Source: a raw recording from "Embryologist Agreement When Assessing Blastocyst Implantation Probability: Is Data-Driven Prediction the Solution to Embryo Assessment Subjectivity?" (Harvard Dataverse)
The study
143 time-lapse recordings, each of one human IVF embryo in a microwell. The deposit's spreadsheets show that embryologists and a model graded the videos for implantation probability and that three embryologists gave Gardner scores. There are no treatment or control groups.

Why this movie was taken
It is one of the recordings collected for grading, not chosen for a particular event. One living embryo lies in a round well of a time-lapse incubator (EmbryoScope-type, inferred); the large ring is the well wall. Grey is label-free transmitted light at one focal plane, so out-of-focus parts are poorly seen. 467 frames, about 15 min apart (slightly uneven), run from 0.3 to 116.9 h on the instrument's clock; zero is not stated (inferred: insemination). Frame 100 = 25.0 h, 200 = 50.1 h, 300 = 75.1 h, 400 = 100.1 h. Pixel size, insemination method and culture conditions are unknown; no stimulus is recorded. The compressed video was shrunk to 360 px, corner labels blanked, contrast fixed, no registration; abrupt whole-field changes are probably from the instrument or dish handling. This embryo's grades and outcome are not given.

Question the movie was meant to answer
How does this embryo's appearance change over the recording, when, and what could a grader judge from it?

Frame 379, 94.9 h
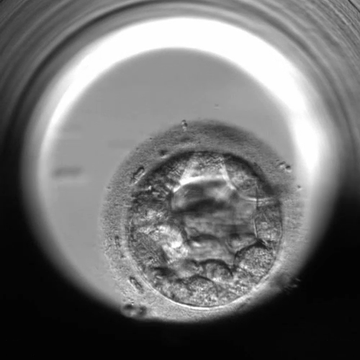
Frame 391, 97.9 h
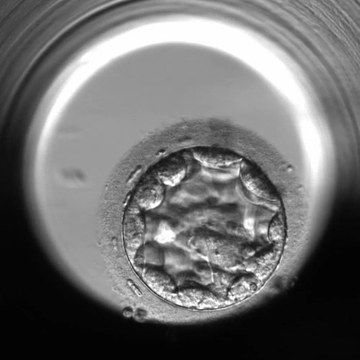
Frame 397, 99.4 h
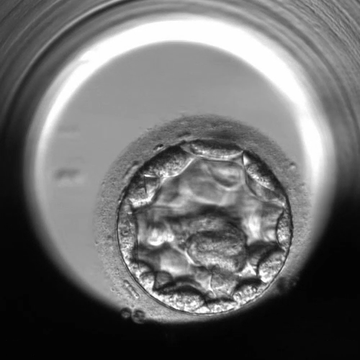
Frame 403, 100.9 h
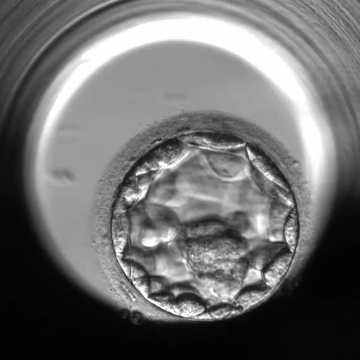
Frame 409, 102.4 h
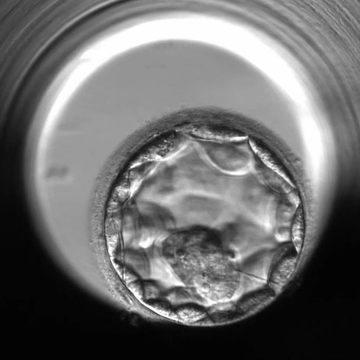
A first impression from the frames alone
The zona appears to lose cross-section rather than only stretch, with a marked change in texture around 104 to 105 h. The zona's outer edge barely moves until about 98 h while the embryo grows into it. By about 105 h the broad granular layer has become a narrow line. My rough readings from the contact sheets suggest that a shell of constant volume should still be roughly two to three times thicker at the end than the line I can see. The thinning is seen in the frames; the loss of material is inference. Compression of a hydrated matrix, protease activity before hatching, or a faint outer layer slipping below contrast could each explain it. The disappearance of granular texture between 104.1 and 105.4 h looks faster than the slow widening of the embryo, which would favour a change of material or of focus over pure geometry.

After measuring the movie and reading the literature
Embryo coat thins more than expected, cause unsettled
In this one human blastocyst the outer coat, traced on its well-lit left side, thins gradually to less than stretching at constant volume would predict, but the size of the shortfall (about 15 to 50%) depends on where the blurred edge is placed, there is no clear break at 104-105 h, and its cause (squeezed-out fluid, an optical error or digestion) was not tested.

The test that would decide the cause could not be run: it needs several focal planes, a correction for refraction, or protease inhibition. The one indirect test available, whether volume returns when an embryo collapses, did not show recovery.

The zona pellucida, the gel coat around the embryo, thins as this blastocyst expands. I traced it on the well-lit left arc only. Thickness falls from 26-29 px (frames 387-396) to 9.8 px at frame 420, against about 17-18 px for a shell of constant volume. That is a halving of calculated volume. With the outermost optical edge, which includes a dark halo, the shortfall is only 15-25%. A by-eye reading at frame 466, where the zona edge is sharper, again gives a thin band, about 6 px against 13. A speck near the outer surface stays near the measured edge, so a hidden outer layer is unlikely, but the speck measure shares the inner-edge uncertainty.

The change near 104-105 h is not a clear break. Volume keeps its slope, wall sharpness shows no focus step, and the top arc darkens steadily from frame 391 to 425. Texture does dip around then, at the top from 4.5 to 2.8 and on the left from 7.6 to 6.0, while granules stay visible on the left. Shading at the edge of a refracting sphere is the likely cause (inference).

All three other movies opened show thinning with expansion. Volume could be measured in one, YRTF_361, which was herniating: it fell 27% or 17% by frame 402, depending on the edge rule. On collapse the coat thickened from 15.6 to 21.0 px, but constant volume already predicts 19.8, and volume went 619 to 670 by one rule and 737 to 732 by the other. At nearly the same radius before and after, thickness (21.9 and 21.0 px) and granule depth matched (r 0.63, null 0.25). So there was little loss of material over that interval, but reversible squeezing is not demonstrated. A later granule comparison (380-451) was close to its null.

A single focal plane, compression, shrinking to 360 px and the excerpted arc could have produced part of the shortfall; a bias of 2-3 px would matter. I put a real shortfall at about 55% and fluid squeezing as its main cause at 35%.

Zona thinning in human time-lapse is established (PMC11595650, nearest; PMC12985992), and zona volume change by fluid flow is known in compressed porcine oocytes (PMC7979617), although its stretch simulation predicted an overall volume increase. What remains new is a rough volume comparison in two embryos. The source paper could not be read; the record mentions only grading.

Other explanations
(1) Optical underestimate from refraction and a moving dark fringe, with little true loss. For: ratio rises from 0.5 to 0.75-0.85 with the outermost edge; a 2-3 px bias is large for an 8-10 px band; dark band grows with expansion. Against: the band still reads thin by eye at frame 466 with a sharper zona edge; off-equator slicing of an ideal sphere leaves ring area unchanged (inference). About 40%. (2) Protease loss of zona. For: discussed for hatching in PMC11595650; YRTF volume did not recover on collapse. Against: granules persist, and thickness at matched radius is nearly unchanged in YRTF. About 15%, untested. (3) Outer layer lost below contrast. Against: the surface speck stays near the measured edge. About 5%. (4) Focus step at 104-105 h. Against: no wall-sharpness step then. Under 5%. (5) Non-spherical embryo or uneven zona thickness, since only about 50 deg of arc was measured: not excluded; contributes uncertainty.

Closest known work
Nearest: PMC11595650 (passages opened): 2184 human blastocysts in time-lapse; zona thickness falls about 50-55% from blastulation to biopsy, attributed to hydrostatic pressure with possible proteases. Same: the thinning. Left over here: a rough shell-volume comparison in one embryo and a collapse check in another; no such test was seen in the passages read. PMC7979617 (passages opened): porcine oocytes under compression and indentation; zona volume changes modelled as fluid in/outflow. Same: a compressible porous zona. Differs: external load; its simulated equibiaxial stretch gave an overall volume increase with only a densified middle zone, which counts against a simple squeezing prediction. PMC12985992 (partly opened): zona thinning in 64 human blastocysts linked to hatching and pregnancy; names stretch and proteases; thickness at six time points. PMC12652338 and PMC7443135: seen in search a check, not opened.

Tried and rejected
Reversible squeezing as a headline: withdrawn, because YRTF volume did not clearly recover and constant volume predicts most of its rethickening. Granule match is uneven: 370-380 r 0.77 (null 0.17), 380-430 0.63 (0.25), 370-430 0.45 (0.12), 430-451 0.52 (0.28), but 380-451 only 0.31 (0.25), not clearly above null. YRTF frames 390 and 403 have sector SDs of about 5 px and are not relied on; 403 reads 734 just after 402 at 619, showing the noise. Grey-threshold outer edge: fit changed by over 10 px with threshold in early frames. Automatic inner tracking after frame 440 failed. First YRTF run crashed and was rerun with a changed outer-edge window. Main embryo's contraction at 429-432 (thickness 8.2 to 9.2 px; volume 374 to 402) is too small to test reversal. YRTF fits at 438, 444, 460 failed. The trackers searched within a few px of hand-placed guides, so they are not fully independent of my reading.

